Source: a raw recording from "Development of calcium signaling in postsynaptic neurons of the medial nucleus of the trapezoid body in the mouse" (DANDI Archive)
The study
The MNTB is an auditory brainstem relay of glycinergic neurons, each driven by a giant glutamatergic synapse, the calyx of Held. The authors image calcium in slices from mice aged one day to three weeks, spanning hearing onset at about day 12, while giving transmitter receptor agonists or trains of electrical stimuli.

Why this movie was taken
It is one of many recordings made to compare receptor-driven calcium signals across ages, and was not chosen for what it shows. A slice from a male mouse at postnatal day 21 receives NMDA, an agonist of NMDA-type glutamate receptors; time and dose are not stored. Widefield GCaMP fluorescence brightens as calcium rises. Left: fluorescence, fixed contrast, not bleach-corrected. Right: dF/F against each pixel's first 40 s, lightly smoothed, with a rough linear bleaching correction (black -5.3%, dark grey no change, white +16%). Motion is not corrected: paired light and dark edges suggest tissue movement, slowly darkening cells may be bleaching, and bands or uniform shifts may be optical. 199 frames, about 3 s apart, 0 to 595.1 s; pixels binned 4x4; scale not recorded; the picture may be rotated or mirrored.

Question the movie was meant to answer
Does calcium in MNTB cells change when NMDA is applied at this age, and if so when, where and for how long?

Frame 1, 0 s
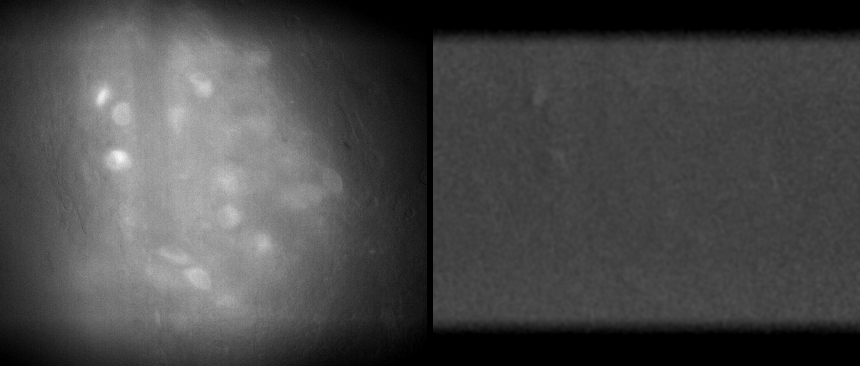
The principal neurons of the MNTB are sign-inverting relays. Each receives glutamate from one calyx of Held wrapped around its soma, fires in close step with it, and releases glycine onto other auditory brainstem nuclei. Fast AMPA receptors carry most of that drive. NMDA receptors also admit calcium, but only when agonist and co-agonist are bound and depolarisation relieves the magnesium block. Bath NMDA bypasses the calyx and tests what these receptors can still do; any rise could also include calcium through voltage-gated channels, release from stores, or activity in neighbouring cells. Work on age disagrees: one study reports that NMDA receptor expression at this synapse falls with development, another that NMDA receptor currents in the auditory brainstem are kept but become faster (both cited in PMC5541344). Mature neurons also gain potassium conductances that resist depolarisation, so at day 21 the size of any response is open.

Here roughly a dozen rounded or oval somata, probably principal neurons, stand out by GCaMP fluorescence from a hazy glow of out-of-focus cells and neuropil. A few are much brighter, which could mean more indicator, a shallower position or higher resting calcium; one frame cannot separate these. The dF/F map is almost uniformly near zero, with no soma clearly above its baseline. Since this frame belongs to that baseline, it sets the starting point rather than proving the cells silent.

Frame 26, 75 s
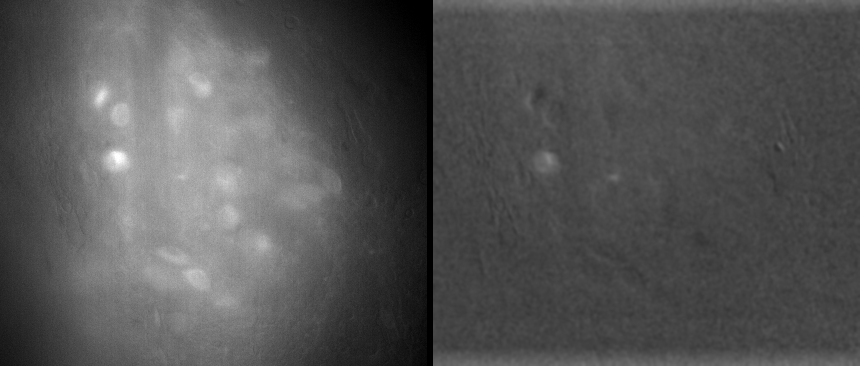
One MNTB soma appears to be raising its calcium while its neighbours stay near baseline. The brightest cell is flat through 36 s, faintly above baseline by 51 s, and clearer at 63 and 75 s, though still only a few percent. Its whole disc brightens, as expected if calcium fills the cytoplasm, whereas the two somata nearest it show paired light and dark edges that mean the tissue has shifted. Because the shift began over the same period, a change of focus could contribute to the rise in this bright cell.

The climb over tens of seconds would suit agonist slowly reaching the cell, with NMDA receptors and perhaps voltage-gated channels admitting calcium, but the application time is unknown and spontaneous activity remains possible. By 75 s a small spot has also brightened deeper in the nucleus, visible in raw fluorescence too; it is much smaller than a soma, so probably a process or small cell, perhaps glial. There is no population-wide response yet.

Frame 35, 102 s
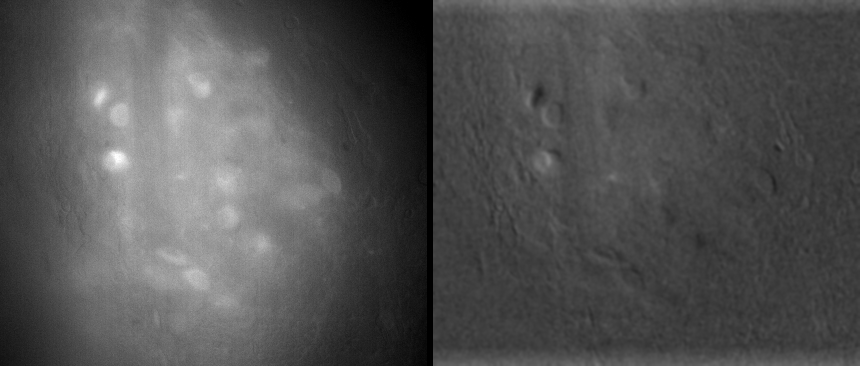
The first soma to respond passes its peak while the nucleus around it begins a slow, shared brightening. Followed as it moves, the brightest soma tops out between 75 and 84 s, about 3% above its starting level, and has lost roughly a quarter of that gain by 102 s. By then its even disc carries a dark rim on one side, a displacement pattern, but the whole cell brightened after moving only a small fraction of its width, and its equally bright, equally shifted neighbour did not brighten. A modest calcium episode is therefore likelier than movement alone, with extrusion now overtaking entry.

The small spot deeper in the nucleus stays bright with no spread to adjacent somata, so it gives no sign of a travelling wave. The haze over the neuropil is strongest in the upper nucleus and grows to about 2% relative to tissue outside; the sudden dimming at 102 s affects outside tissue too and is optical. The remaining lift follows the labelled nucleus, so it is probably calcium in dendrites, other processes and out-of-focus cells, perhaps as agonist arrives, while most focused somata stay near baseline.

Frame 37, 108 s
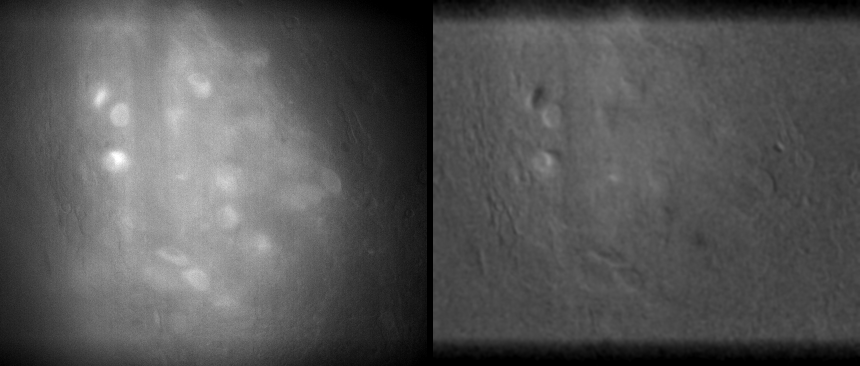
The slow brightening of the nucleus continues, and the soma just above the brightest one may be starting to rise. At 105 s the top and bottom of the field go dark together, cutting straight across somata and neuropil alike, and the signal is mostly back by 108 s; no calcium change would follow such straight edges, so this is a brief illumination or exposure fault. The lift across the tissue between the bands is different: it is confined to the labelled nucleus, where it grows from about 2% to nearly 3% while tissue outside stays close to its starting level. That pattern fits a shared calcium rise in neuropil and deep cells better than an optical change.

The brightest soma still holds part of its earlier elevation beside its dark rim. Its upper neighbour is slightly brighter across its body at 108 s, no longer only edged light and dark, which would be the beginning of a second cell's response if it lasts. The small spot deeper in the nucleus stays faintly bright without recruiting nearby cells.

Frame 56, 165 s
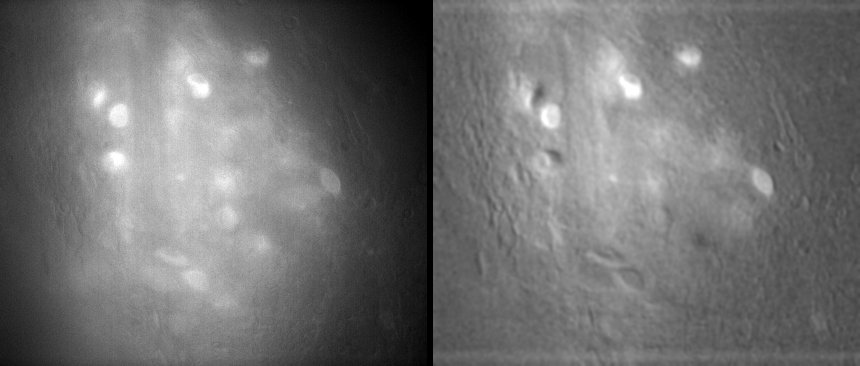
MNTB neurons now respond both together and one by one, on top of a calcium rise shared by the whole nucleus. The soma just above the brightest one climbs smoothly from about 105 s to a plateau near 130 s. At 135 s the upper central soma jumps almost from baseline to its full height within one 3 s frame, together with a diffuse patch beside it; the far-edge soma rises sharply in the same few seconds, and the upper-border soma flashes and falls back before rising for good between 153 and 165 s. So abrupt and scattered an event suggests a burst of firing or a shared input, opening voltage-gated channels and relieving magnesium block, rather than agonist merely diffusing in. A blurred deep patch below the upper central soma follows at 141 to 153 s and partly fades; the soma above the leading one probably joins near 150 s.

The neuropil haze meanwhile grows from about 3% to 7% relative to outside tissue, strongest in the upper and middle nucleus, so dendrites and out-of-focus cells are probably filling with calcium too.

The brightest soma's early elevation has almost gone. The focused lower somata stay near baseline.

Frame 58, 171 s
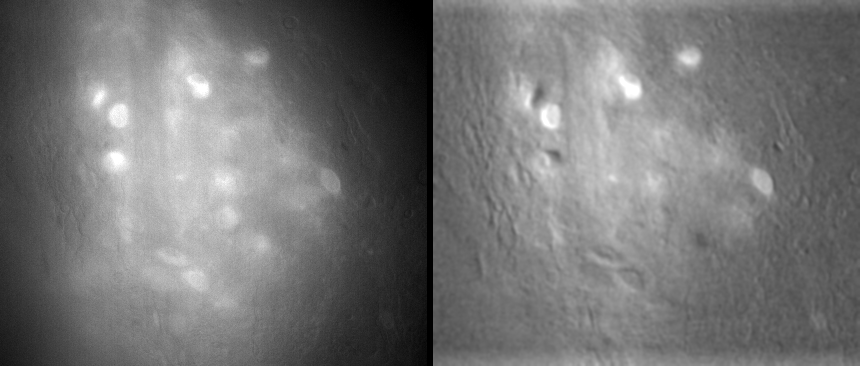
The responding MNTB neurons hold their calcium up, and no new cell joins them. The soma just above the brightest one, the upper central soma and the one near the upper border look much the same at 171 s as at 165 s. The dark bands at 168 s cut across cells and neuropil and vanish by 171 s, so they are another illumination fault rather than a calcium event.

Neurons normally pump calcium out within seconds, so an elevation lasting tens of seconds probably means entry still roughly balances removal, as it would with NMDA still bound. A slow further rise in the upper central soma could be hidden, because it is at the display ceiling. The far-edge soma dims slightly further, which supports the earlier hint of easing; receptor desensitisation or stronger extrusion could explain it, but so could a small change in focus. The brightest soma keeps its shift pattern.

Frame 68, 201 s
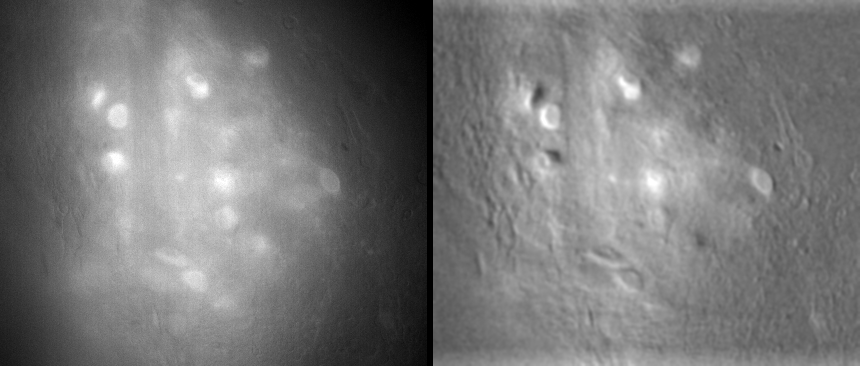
Calcium is now rising in another MNTB neuron while the early responders ease, so the response is changing hands rather than rising and falling as one. A soma in the middle of the nucleus, already creeping up for half a minute, climbs steeply from about 177 s and reaches its top near 201 s, in raw fluorescence too and without the dark edge of a shift. Its blurred halo suggests that it lies deeper, so NMDA may have reached it later, though weaker receptor drive or slower relief of magnesium block would also delay it.

Meanwhile the soma near the upper border turns down at about 180 s and has lost a third of its rise by 201 s. The soma above the brightest one and the far-edge soma fall by about as much, and the upper central soma by about a fifth, partly hidden by the display ceiling. The neuropil haze stops growing near 177 s and eases slightly. Extrusion probably now outpaces entry in these cells, through receptor inactivation, falling agonist or the end of the shared burst; refocusing could contribute. The focused lower somata remain without a clear response.

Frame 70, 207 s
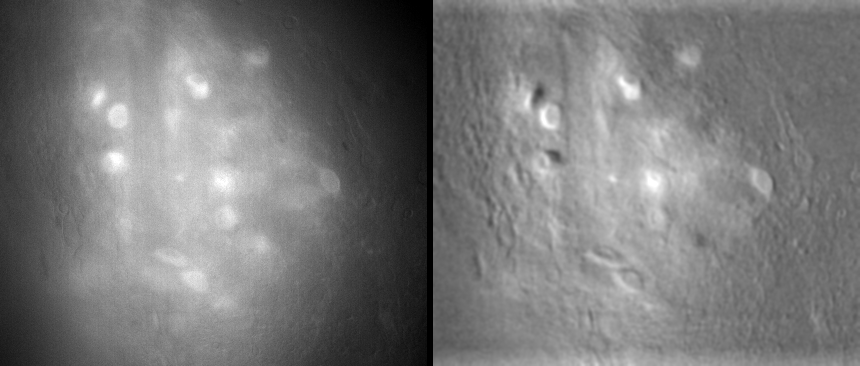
The MNTB neurons hold their calcium pattern over these six seconds, with no new cell recruited. The late-responding soma in the middle of the nucleus stays strongly elevated at 204 and 207 s but does not clearly climb further, so calcium entry may now be close to balanced by removal, although it is near the display ceiling and a small extra rise could be hidden. The upper central soma is also still high, while the far-edge soma and the one near the upper border keep their reduced elevation without a further clear drop. Their easing is therefore gradual, more like slowly declining entry than a sudden end to it.

The darkening at 204 s crosses cells and neuropil alike and has gone by 207 s, another illumination fault. The two lower somata keep their paired light and dark edges, which mean displacement, so they still give no sign of an NMDA response.

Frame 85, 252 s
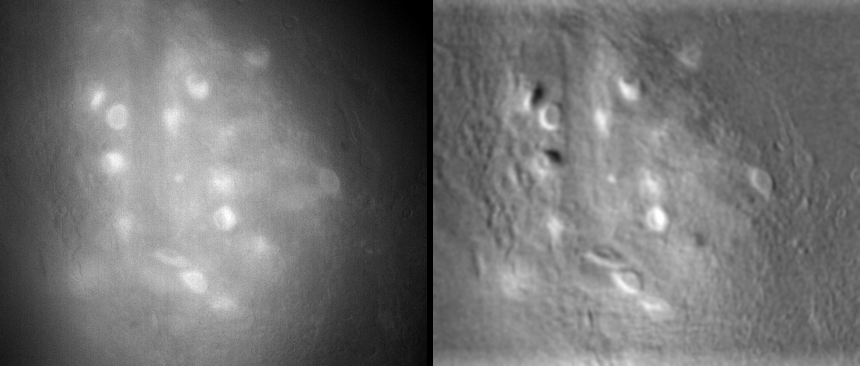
The NMDA response passes to another set of MNTB neurons, extending the staggered pattern into the lower nucleus. The soma just below the mid-nucleus responder is rising by about 210 s, passes half its height near 225 s and is strong by 237 s. An elongated cell below the upper central soma follows from about 215 s and is bright by 252 s. In the lower group, the rounded soma and the flattened soma lowest of all brighten by 252 s, in raw fluorescence too, so one of the two somata I called unresponsive now probably responds despite its shift edge. A blurred soma and a diffuse patch at the side of this group rise as well.

Meanwhile the mid-nucleus soma falls from about 210 s to two thirds of its peak, and the upper central, far-edge and upper-border somata keep fading. Each cell therefore has its own calcium episode, with removal later overtaking entry. Recruitment broadly moves toward the lower nucleus, and the neuropil haze also climbed later there than in the upper nucleus, but the late elongated cell breaks that order. Uneven agonist arrival by position and depth, plus differing excitability, could explain this better than a simple wave.

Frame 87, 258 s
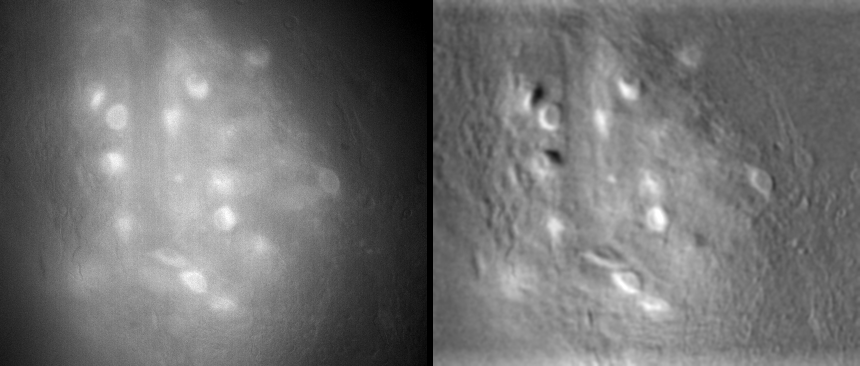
The lower MNTB neurons that joined last are still filling with calcium. Over these six seconds the rounded lower soma gains about two fifths on its earlier rise and the flattened lowest soma about a quarter, while the tissue around them stays level, so the increase belongs to the cells. Entry clearly exceeds removal in both. The bright lower rim of the rounded soma remains partly a shift edge, but movement would not raise its whole body while the background holds.

The soma below the mid-nucleus responder is at its top, more than 20 s after becoming strong, which suggests sustained entry, probably through NMDA receptors that are still active. The elongated cell below the upper central soma has also levelled off. The mid-nucleus soma and far-edge cell hold their reduced levels, so their decline is not abrupt. No new cell clearly joins. The dark bands at 255 s cut across cells and neuropil alike and are gone by 258 s, another illumination fault.

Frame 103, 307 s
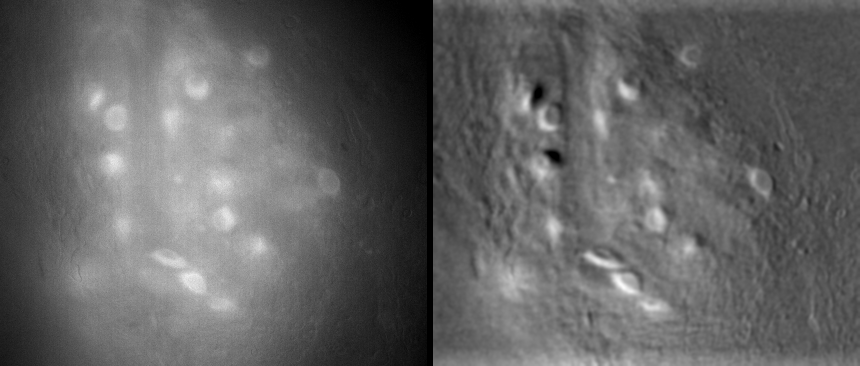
Calcium peaks and turns over in the lower MNTB neurons while two more cells begin to respond. The rounded lower soma and the flattened lowest one keep climbing to about 270 s, then ease by a fifth. The soma below the mid-nucleus responder fades gradually from about 265 s but still holds three quarters of its peak at 307 s, so these episodes decay over a minute or more, far more slowly than neurons normally clear calcium. That suggests entry wanes rather than stops. The elongated cell below the upper central soma also eases.

The elongated lower soma, the second I had called unresponsive, starts near 265 s, climbs most steeply between 280 and 298 s and reaches its top by 307 s, in raw fluorescence too; its bright and dark edges show that movement exaggerates the change. On the far-edge side of the lower group, a blurred soma begins at about 292 s and is nearly halfway up its rise by 307 s, so recruitment is still under way.

Such late starts suggest that agonist is still present, which would make receptor inactivation or stronger extrusion likelier than washout for the fading cells. The neuropil haze is sinking too, though some of its steps are shared with outside tissue and are optical.

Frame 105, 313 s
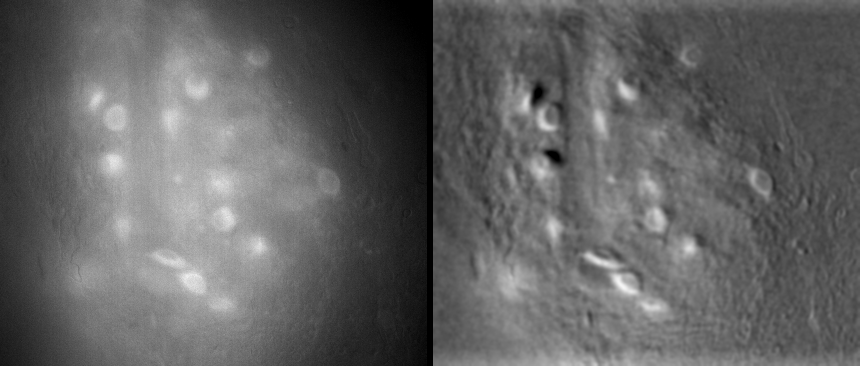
One MNTB neuron is filling with calcium while the others hold or ease. The blurred soma between the one below the mid-nucleus responder and the far edge gains about half again on its rise in these six seconds, whole-body and in raw fluorescence, so entry there is near its fastest. It starts more than two minutes after the first scattered somata jumped, which fits late agonist arrival in deeper tissue or a cell slow to depolarise enough to relieve magnesium block.

The elongated lower soma has levelled off at its top. The rounded lower soma, the flattened lowest one and the soma below the mid-nucleus responder weaken only slightly, and the diffuse patch on the opposite side of the lower group holds. Persistent elevation in these cells probably means that residual entry, through NMDA receptors and perhaps voltage-gated channels, still nearly matches extrusion. The bright rims of the lower pair still mix calcium with displacement. The dark bands at 310 s cut across cells and neuropil alike and have gone by 313 s, another illumination fault.

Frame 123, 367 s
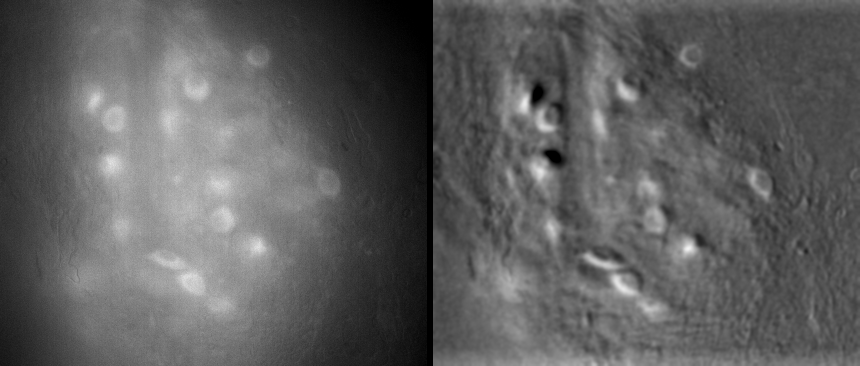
Calcium is now declining across most of the responding MNTB neurons while one last soma completes its rise. That blurred soma, between the soma below the mid-nucleus responder and the far edge, is clearly up by 322 s, tops out at about 328 to 340 s and still holds four fifths of its peak at 367 s, with a brighter centre in raw fluorescence too. A dark notch on one side shows that displacement adds to the change in the map, but the cell brightens as a whole, so calcium entry probably rose.

Elsewhere the fall is slow. The rounded lower soma, the flattened lowest one and the soma below the mid-nucleus responder each lose about a third of what they held at 313 s, and the elongated lower soma about a quarter. The blurred soma on the opposite side of the lower group falls least. No other cell joins, so recruitment may be ending. Extrusion probably outpaces a dwindling NMDA-driven entry, through inactivation or falling agonist. The late riser makes complete washout less likely, though deep tissue may retain agonist longer.

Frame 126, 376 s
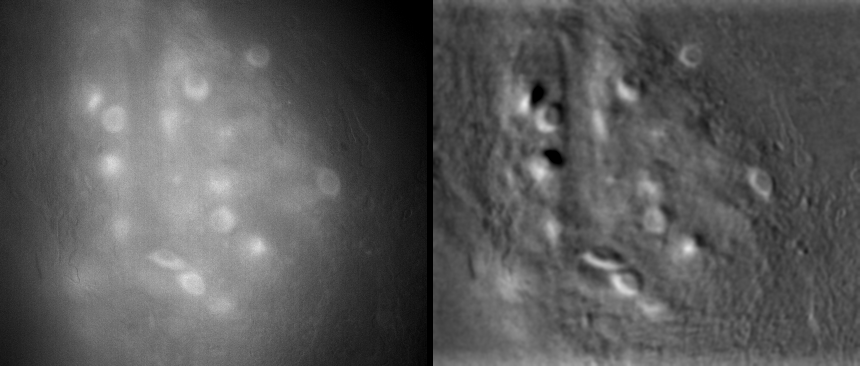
The MNTB neurons continue their slow decline over these nine seconds, with no new cell recruited and no responder dropping sharply. The last riser, between the soma below the mid-nucleus responder and the far edge, loses about a tenth of its remaining elevation by 376 s, part of a gradual fall already under way before this interval. It has been up for about a minute, which suggests continued entry, probably through NMDA receptors, now slightly exceeded by extrusion.

The mid-nucleus soma and the one below it keep residual elevations, roughly a third and two fifths of their peaks, and hardly change over so short a time. The bright and dark rims of the elongated and rounded lower somata are unchanged at this scale; they record tissue displacement and cannot by themselves be read as sustained calcium. The dark bands at 373 s cut across cells and neuropil alike and have gone by 376 s, another illumination fault.

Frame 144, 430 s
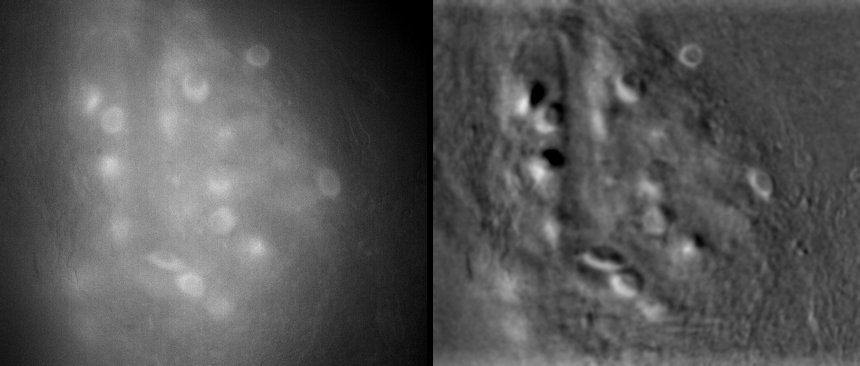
Calcium keeps falling in the MNTB neurons, and the lowest soma changes shape. The last clear responder, between the soma below the mid-nucleus responder and the far edge, dims steadily through this interval and reaches half its peak by about 427 s, some two minutes after it passed half-height on the way up. As in earlier responders, extrusion probably overtakes an NMDA-driven entry that wanes slowly. The soma below the mid-nucleus responder loses about two fifths of its remaining elevation, and the upper central soma returns to its starting contrast with its surroundings.

The flattened lowest soma rounds up into a broader oval, and its rounded neighbour also widens. Water following sodium and chloride into depolarised cells could swell them, as reported for neurons exposed to excitotoxic agonists (PMC3758302), but the tissue is still drifting and a different level of each cell coming into focus could give the same outline. A second diffuse patch below the first, beside the lower group, stands out more only because its surroundings fade; it does not brighten, so it is no evidence of late recruitment.

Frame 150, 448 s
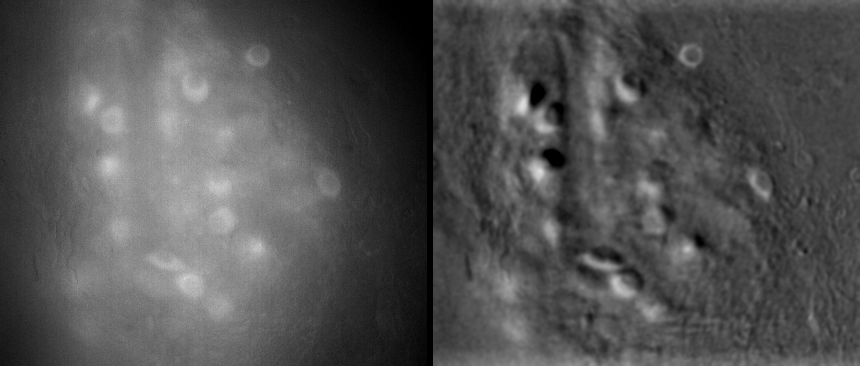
The MNTB neurons stay in the declining phase of their response, with no new cell recruited and no second rise in those that responded earlier. The last clear responder, between the soma below the mid-nucleus responder and the far edge, loses another fifth of its remaining elevation by 448 s, at about the same pace as before. Its fall has not stalled, so extrusion is still ahead of whatever entry remains.

The rounded lower soma and the one below the mid-nucleus responder slip a little further, while the mid-nucleus soma holds a faint residue. The blurred soma and the diffuse patches beside the lower group keep their level and neither spread nor sharpen. The lowest soma keeps its rounder outline. The lower pair's rims are almost unchanged, so drift over these 18 s is slight. The dark bands at 445 s are another illumination fault, gone by 448 s.

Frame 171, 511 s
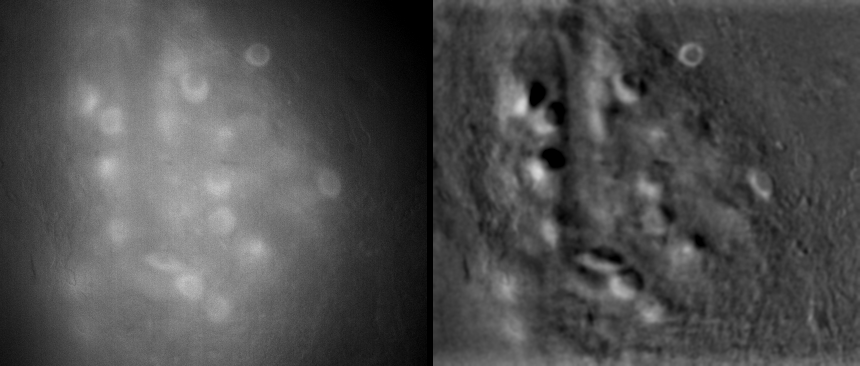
Several MNTB neurons come back to about their starting contrast with the tissue around them, with no new cell recruited and no second response. By 511 s the last clear responder has lost two thirds of what it held at 448 s, the soma below the mid-nucleus responder and the rounded lower soma keep only a tenth or less of their peaks, and the elongated cell below the upper central soma has no excess left. Extrusion has probably cleared most of their calcium, though bleaching and drift also reduce contrast. The mid-nucleus soma, the far-edge soma and the blurred soma beside the lower group keep a steady excess instead, from continued entry or a changed focus.

The lowest soma, flat when it responded, now forms a nearly circular disc with sharper edges. That sharpening favours a new level of the cell coming into focus, although swelling could add to it. The upper-border soma likewise keeps a nearly complete bright ring with a sharper outline. GCaMP is usually excluded from the nucleus, so its ring could be residual calcium in the cytoplasm, or the same cytoplasm better focused. The dark bands at 481 s are another illumination fault.

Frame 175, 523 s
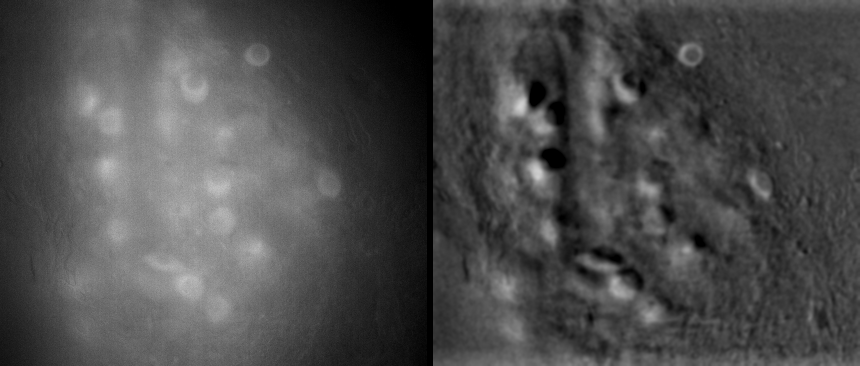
The MNTB neurons show little calcium change over these 12 s: no new cell is recruited, no earlier responder rises again, and none drops sharply. The last clear responder and the soma below the mid-nucleus responder slip slightly further toward their starting contrast, and the mid-nucleus soma keeps its faint elevation. The decline seen up to 511 s is therefore close to the limit of detection here, as extrusion finishes clearing these cells or the remaining contrast becomes mostly displacement.

The soma near the upper border keeps its ring, the lowest soma its round disc, and the elongated and rounded lower somata their paired rims, so focus and position are nearly steady. The diffuse patches beside the lower group persist without spreading. The dark bands at 514 and 520 s cut across cells and neuropil alike and are gone by 523 s, further illumination faults.

